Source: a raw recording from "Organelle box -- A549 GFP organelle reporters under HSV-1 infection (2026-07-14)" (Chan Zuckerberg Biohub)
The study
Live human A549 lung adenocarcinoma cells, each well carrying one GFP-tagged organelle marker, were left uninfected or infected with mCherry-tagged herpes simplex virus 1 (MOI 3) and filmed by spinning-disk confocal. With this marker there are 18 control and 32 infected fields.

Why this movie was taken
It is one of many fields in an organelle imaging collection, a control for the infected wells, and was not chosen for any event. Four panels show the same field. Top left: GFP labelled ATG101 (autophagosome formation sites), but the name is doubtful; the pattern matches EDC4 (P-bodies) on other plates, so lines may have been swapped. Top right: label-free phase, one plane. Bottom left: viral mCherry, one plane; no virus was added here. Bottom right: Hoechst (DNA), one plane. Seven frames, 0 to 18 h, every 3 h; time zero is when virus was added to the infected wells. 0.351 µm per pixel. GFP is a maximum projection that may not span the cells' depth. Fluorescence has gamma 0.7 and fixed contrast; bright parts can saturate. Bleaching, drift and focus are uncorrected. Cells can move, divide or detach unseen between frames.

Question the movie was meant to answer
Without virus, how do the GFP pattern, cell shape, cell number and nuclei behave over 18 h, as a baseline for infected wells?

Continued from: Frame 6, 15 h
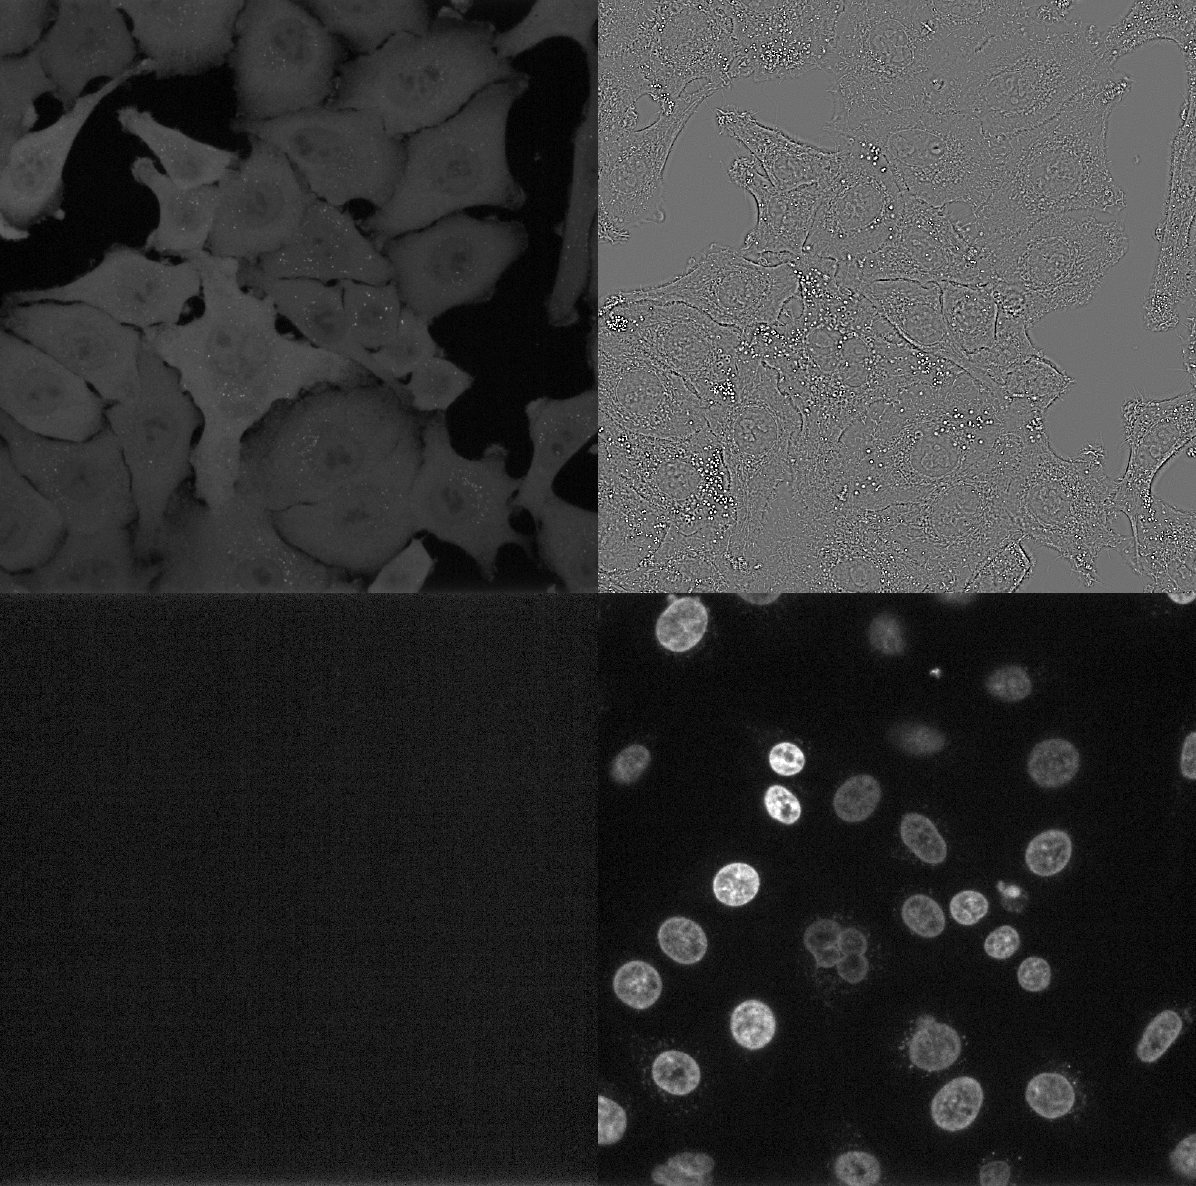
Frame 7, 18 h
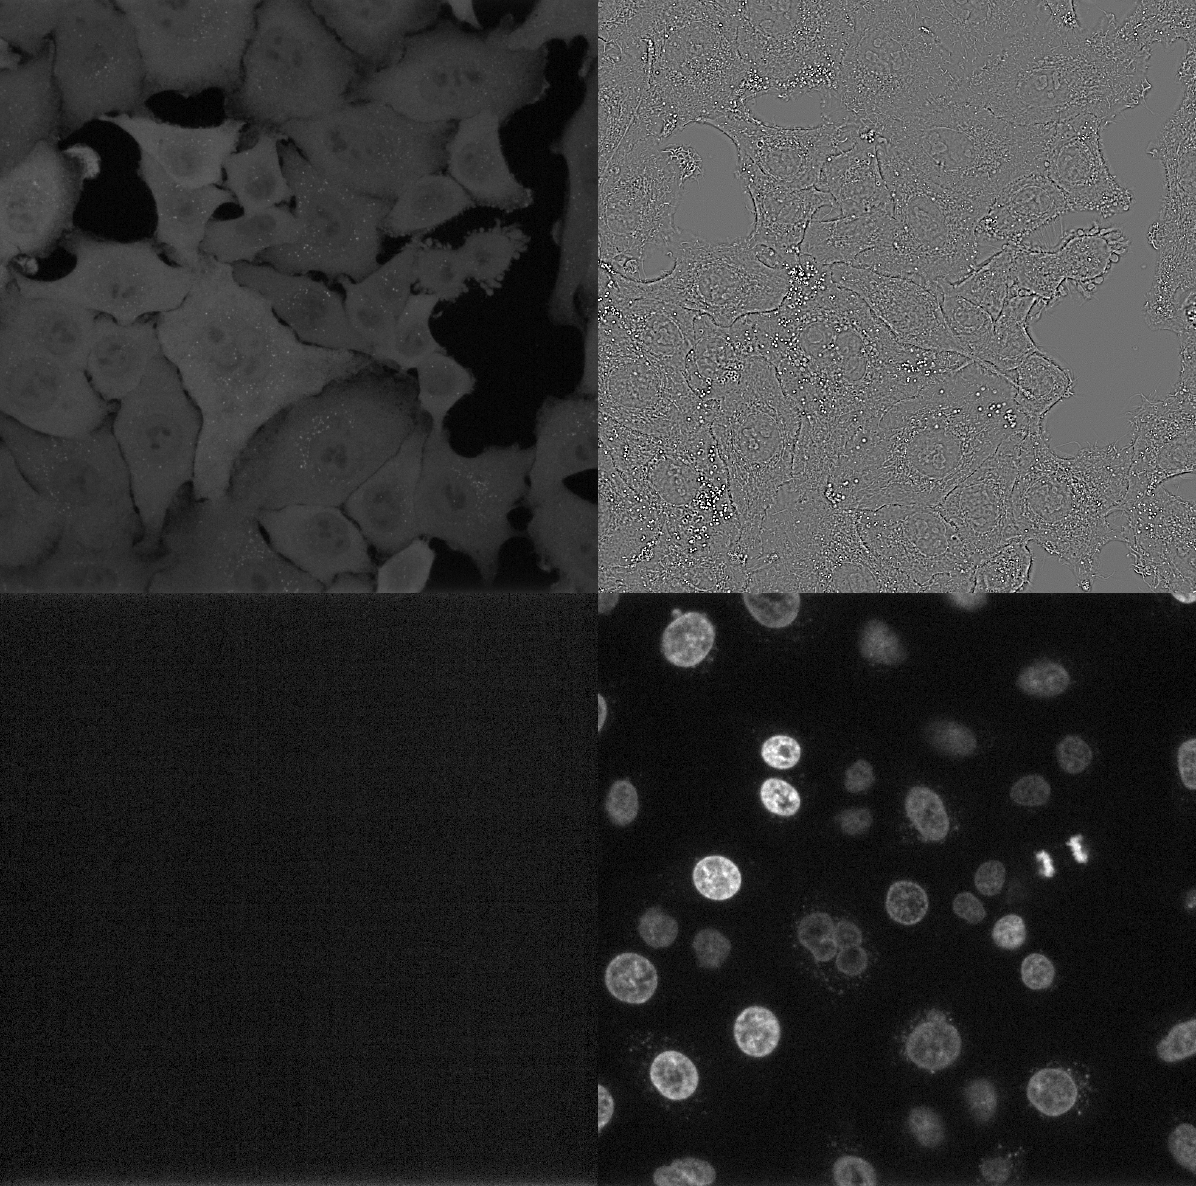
The uninfected cells enter a burst of division. Five single nuclei have each given way to a pair of smaller, fainter nuclei in separate, already respread cells: beside the strongly Hoechst-stained pair, at the upper right, left of the multinucleate cell, in the lower island and near the right flank. Such clustering suggests partial synchrony, perhaps from plating, though chance is possible.

At the right flank, the formerly isolated oval cell is caught in late anaphase or early telophase, with two parallel chromosome bars about 12 µm apart and a waist between them. Blebs crowd its outer pole and fringe its inner half. In other dividing mammalian cells, anaphase blebs form mainly at the poles and ease pressure differences while the furrow contracts (PMC8065111), so this need not be death.

The compact DNA of the apoptotic remnant is gone, through detachment or engulfment, leaving at most a faint Hoechst haze. The multinucleate cell keeps its nuclei and its GFP puncta, while the new daughters hold from almost none to a moderate number, on average fewer than undivided neighbours. Division and spreading narrow several gaps, and mCherry stays at background.

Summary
Uninfected A549 cells grow as a motile epithelial island: actin-based spreading probably closes gaps while division adds cells. From 0 to 9 h, the cells mainly crawled, flattened and made contacts, and their nuclei broadened; refractile droplets, probably lipid or endolysosomes, clustered and moved. By 12 h, the broad upper cell had been replaced by two, very probably through unseen division, and a right-flank cell was in anaphase or early telophase with a furrow. By 15 h that cell had become two daughters, the very large top cell had probably also divided, and a small rounded cell showed collapsed DNA, probably from apoptosis; its compact DNA was gone at 18 h. Between 15 and 18 h, five nuclei gave way to pairs of smaller ones, and another cell was caught in late anaphase or early telophase. A multinucleate giant cell kept its nuclear cluster throughout. The GFP-tagged protein stayed diffuse with puncta, which are P-bodies if it is EDC4 or autophagosome initiation sites if it is ATG101.

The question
The movie answers clearly for shape, number and nuclei, but only partly for GFP. Cells spread and made contacts, and their cover rose from about 53% to 89% of the field (0 to 18 h). Nuclei in view rose from roughly 25 to 40, counting the multinucleate cluster once, through division and migration, mostly late. Intact nuclei usually stayed smooth and often enlarged, apart from stable lobed or multinucleate forms, mitosis and one probable death (15 h). GFP puncta persisted, but their density fell about fourfold at 3 h, recovered by 12 h and dropped again by about a third at 15 h. Another field of this well shows the same 3 h dip and 12 h recovery, while two fields of another control well mainly decline, so well-wide focus or handling may contribute. Diffuse GFP rose by about a third overall, so net bleaching does not explain the baseline. Focus and uncertain marker identity still prevent a turnover reading. One field cannot give rates.

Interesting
1. The late divisions may reflect partial cell-cycle synchrony, perhaps from plating or medium change. The clustering is clear here, and a field in another control well also divides heavily at 15 to 18 h; a second field of this well divides more evenly, so chance or local effects remain possible. Mitotic counts across all 18 control fields, then FUCCI imaging every 10 minutes, would test it.

2. The four most intensely Hoechst-stained cells, including the close pair, stayed undivided while several dimmer neighbours divided. They could retain more dye through low ABCG2 efflux, contain more DNA, or be slowed by dye-induced damage. One lower-island nucleus that divided had nearly as much total signal as the close pair, and the sample is small, so confidence is low. Single-cell tracking, ABCG2 inhibition, fixed-cell DNA content and γH2AX staining with a dye dose series would separate these.

3. Extranuclear Hoechst specks became more evident around several intact nuclei, including the giant cell's cluster. Lysosomal dye, mitochondrial DNA or micronuclear fragments could explain them; I favour the first two, with moderate confidence, though focus contributes. LysoTracker, TFAM and lamin co-imaging, with a delayed-dye control, would decide.

